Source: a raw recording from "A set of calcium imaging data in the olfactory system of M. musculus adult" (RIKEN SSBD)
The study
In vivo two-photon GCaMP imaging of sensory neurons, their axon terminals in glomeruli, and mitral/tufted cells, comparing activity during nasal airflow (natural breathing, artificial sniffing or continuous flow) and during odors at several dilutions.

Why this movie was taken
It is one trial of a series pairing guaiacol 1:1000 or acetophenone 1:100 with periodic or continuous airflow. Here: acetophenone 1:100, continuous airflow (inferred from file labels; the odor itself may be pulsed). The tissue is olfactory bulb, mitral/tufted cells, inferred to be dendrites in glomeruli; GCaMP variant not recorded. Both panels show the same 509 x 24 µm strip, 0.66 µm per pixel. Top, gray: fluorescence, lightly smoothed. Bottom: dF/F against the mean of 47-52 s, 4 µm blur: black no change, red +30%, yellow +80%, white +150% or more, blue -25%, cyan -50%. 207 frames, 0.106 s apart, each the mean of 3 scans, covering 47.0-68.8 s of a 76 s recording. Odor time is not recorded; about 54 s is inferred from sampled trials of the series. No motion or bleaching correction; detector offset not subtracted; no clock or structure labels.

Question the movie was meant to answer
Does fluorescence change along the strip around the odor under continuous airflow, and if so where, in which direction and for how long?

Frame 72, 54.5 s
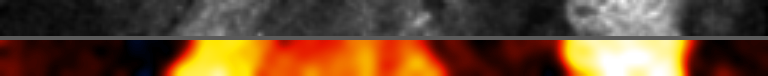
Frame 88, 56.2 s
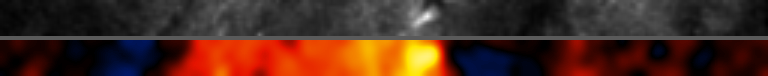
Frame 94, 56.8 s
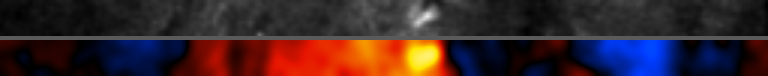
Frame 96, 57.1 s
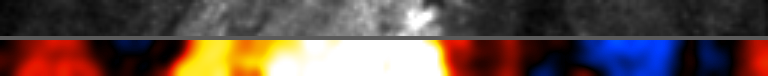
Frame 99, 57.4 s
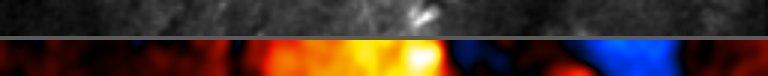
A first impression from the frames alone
Glomeruli that respond most strongly at onset fall silent first; the weakest starter becomes the most durable. Seen: at 54.5 s the mitral/tufted dendrites rank bright (about +100 to +150% or more), dimmer (about +80%), driven zone (about +40-50%). The order of loss is the same: bright near baseline by 56.2 s, dimmer below its mean from about 58.0 s, while the zone grows to about +150% and keeps surging until 60.1 s. At 55.0 s the bright and dimmer dendrites stay high while the zone has nearly collapsed, so the strongest starters are also the least phasic early on. Inference: high-affinity receptors may recruit their sensory neurons first, hold them depolarized between pulses and drive them into adaptation or depolarization block, while low-affinity neurons recover between pulses and follow each one. Graded intraglomerular inhibition could give the same order. With only three zones the ranking could be chance.

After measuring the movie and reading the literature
Strongest odor starters fall silent, order not fixed
In three of three trials with one odor, the two spots in a mouse's smell center that started most strongly fell below rest while a spot that started more weakly kept pulsing, but which of the two went first was not fixed, and the cause, probably overdriven sensory cells as already reported by others, was not tested here.

No sensory input was imaged and neither concentration nor receptor affinity was varied, so the proposed cause is untested. The exact order claimed holds in 2 of 3 acetophenone movies; the third reverses the first two places.

What is seen is coarser. In 3 of 3 acetophenone movies, two strongly starting glomeruli fall below rest during the odor while the zone between them, weaker at onset, keeps pulsing. In movie 49 the bright one crosses baseline at 56.5 s, the dimmer at 58.1 s and the zone only at 61.0 s, after its pulses end. Under periodic airflow the dimmer goes first, at 56.4 against 56.9 s. The bright-over-dimmer rank also depends on normalization and on a rising-edge frame. Among weaker regions some persist and one declines, without a significant within-trial correlation. All movies show the same strip, so the claim covers three regions in one field.

Display and averaging do not create the losses: crossings survive random sub-regions and different smoothing, and losses stop at glomerular borders. Averaging does make exact troughs and first-peak ranks approximate.

The other odor helps. With guaiacol the bright glomerulus rises almost as high but returns to rest after the first pulse and keeps pulsing in 3 of 3 movies; with acetophenone it stays high after the first pulse and goes silent in 3 of 3. In movie 51 the silenced glomeruli lose sniff-locked signal while a nearby region keeps it.

Overdriven sensory neurons explain this best, at about 60%. Several measurements count against a simple version. In 2 of 3 acetophenone movies the dimmer glomerulus returns nearly to rest between shrinking pulses before it falls silent. With guaiacol the bright glomerulus also declines despite full troughs, and its cycle mean drops below baseline during the odor in 2 of 3 movies. Enlarged pulses after recovery appear in 1 of 2 silenced glomeruli, in one movie. Inhibition or depression inside the glomerulus remains a serious rival.

The kind of event is known. PMC11633753 shows the most sensitive mouse glomerulus adapting rapidly below baseline with stronger odor, in output cells and nerve terminals, and models it as depolarization block. PMC8059884 shows stronger adaptation of glutamate input at higher concentration. What is left as new, earlier failure of the dimmer glomerulus under periodic airflow, rests on one trial. The source paper could not be read.

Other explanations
1. Inhibition within the glomerulus, presynaptic gain control or synaptic depression: about 22%. For: local loss, and dimmer's gradually shrinking pulses (2 of 3). Against: a similar first peak with guaiacol does not silence bright (3 of 3), though calcium peak is only a proxy for input. PMC8474650 documents adaptation arising in the bulb. Needs terminal imaging.
2. Lateral inhibition from the zone: about 6%. Against: with guaiacol the zone is equally active and bright keeps pulsing (3 of 3). Other, unimaged glomeruli could still inhibit.
3. Block in mitral/tufted dendrites, or indicator saturation: about 10%. Saturation may compress first peaks, so the equal-peak argument is weaker than it looks; it cannot give signal below baseline. Dendritic block is untested.
4. Movement, focus, bleaching, display: about 2%. Losses stop at glomerular borders, repeat, and bright partly recovers by 65-67 s.
5. Chance: the exact three-way order is not stable (2 of 3).

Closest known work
PMC11633753 (opened, passages read): nearest. The most sensitive mouse glomerulus switches from sustained to rapidly adapting, below baseline, with stronger odor, also in nerve terminals; the authors' model gives depolarization block and rebound. Same: fast loss below baseline while other glomeruli respond. Different: ethyl tiglate and hexyl acetate, concentration varied; not this airflow preparation.
PMC8059884 (opened, passages read): glutamate onto mitral/tufted dendrites adapts more and follows inhalation less at higher concentration; one example has the most sensitive glomerulus adapting while others facilitate. Different: glutamate sensor, other odors.
PMC7198493 (opened, passages read): depolarization silences sensory neurons, shown chiefly when olfactory marker protein is missing.
PMC11908152 (opened, passages read): more sensitive glomeruli respond less at high concentration, attributed to bulb inhibition and said not to be rapid adaptation.
PMC8474650 (opened, passages read): output declines over repeated presentations while input stays relatively stable; favors rival 1.
PMC4585128 (opened, passages read): habituation after 30 s of odor is uniform across response strengths; no strength ranking, but another time scale.
PMC6666444 (Lecoq 2009): could not be opened.
Left as new: only the airflow effect on dimmer, seen in one periodic trial.

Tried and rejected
Exact ranking by onset amplitude: fails in 1 of 3 acetophenone movies and is not significant across regions within a trial. Pooled correlation: not independent. First-trough rule: separates bright with acetophenone from bright with guaiacol, but is not a graded predictor, and dimmer becomes pulsatile before silence. Lateral inhibition by the zone: not supported.
Processing check: 200 random sub-regions per trace, 5- and 7-frame means, and alternate frames. Every acetophenone crossing of bright and dimmer survives with the same order within each movie; first peaks change by at most 0.03 in those traces. The guaiacol bright crossing does move by 1-2 s in movie 54, so it is not a firm event. A constant detector offset cannot change the sign of dF. Three-scan averaging (0.106 s) leaves about 5-6 samples per 0.6 s pulse, so exact troughs and first-peak ranks are approximate. The file is an excerpt ending at 68.8 of 76 s, so late recovery is cut off. A single plane cannot exclude all focus change.

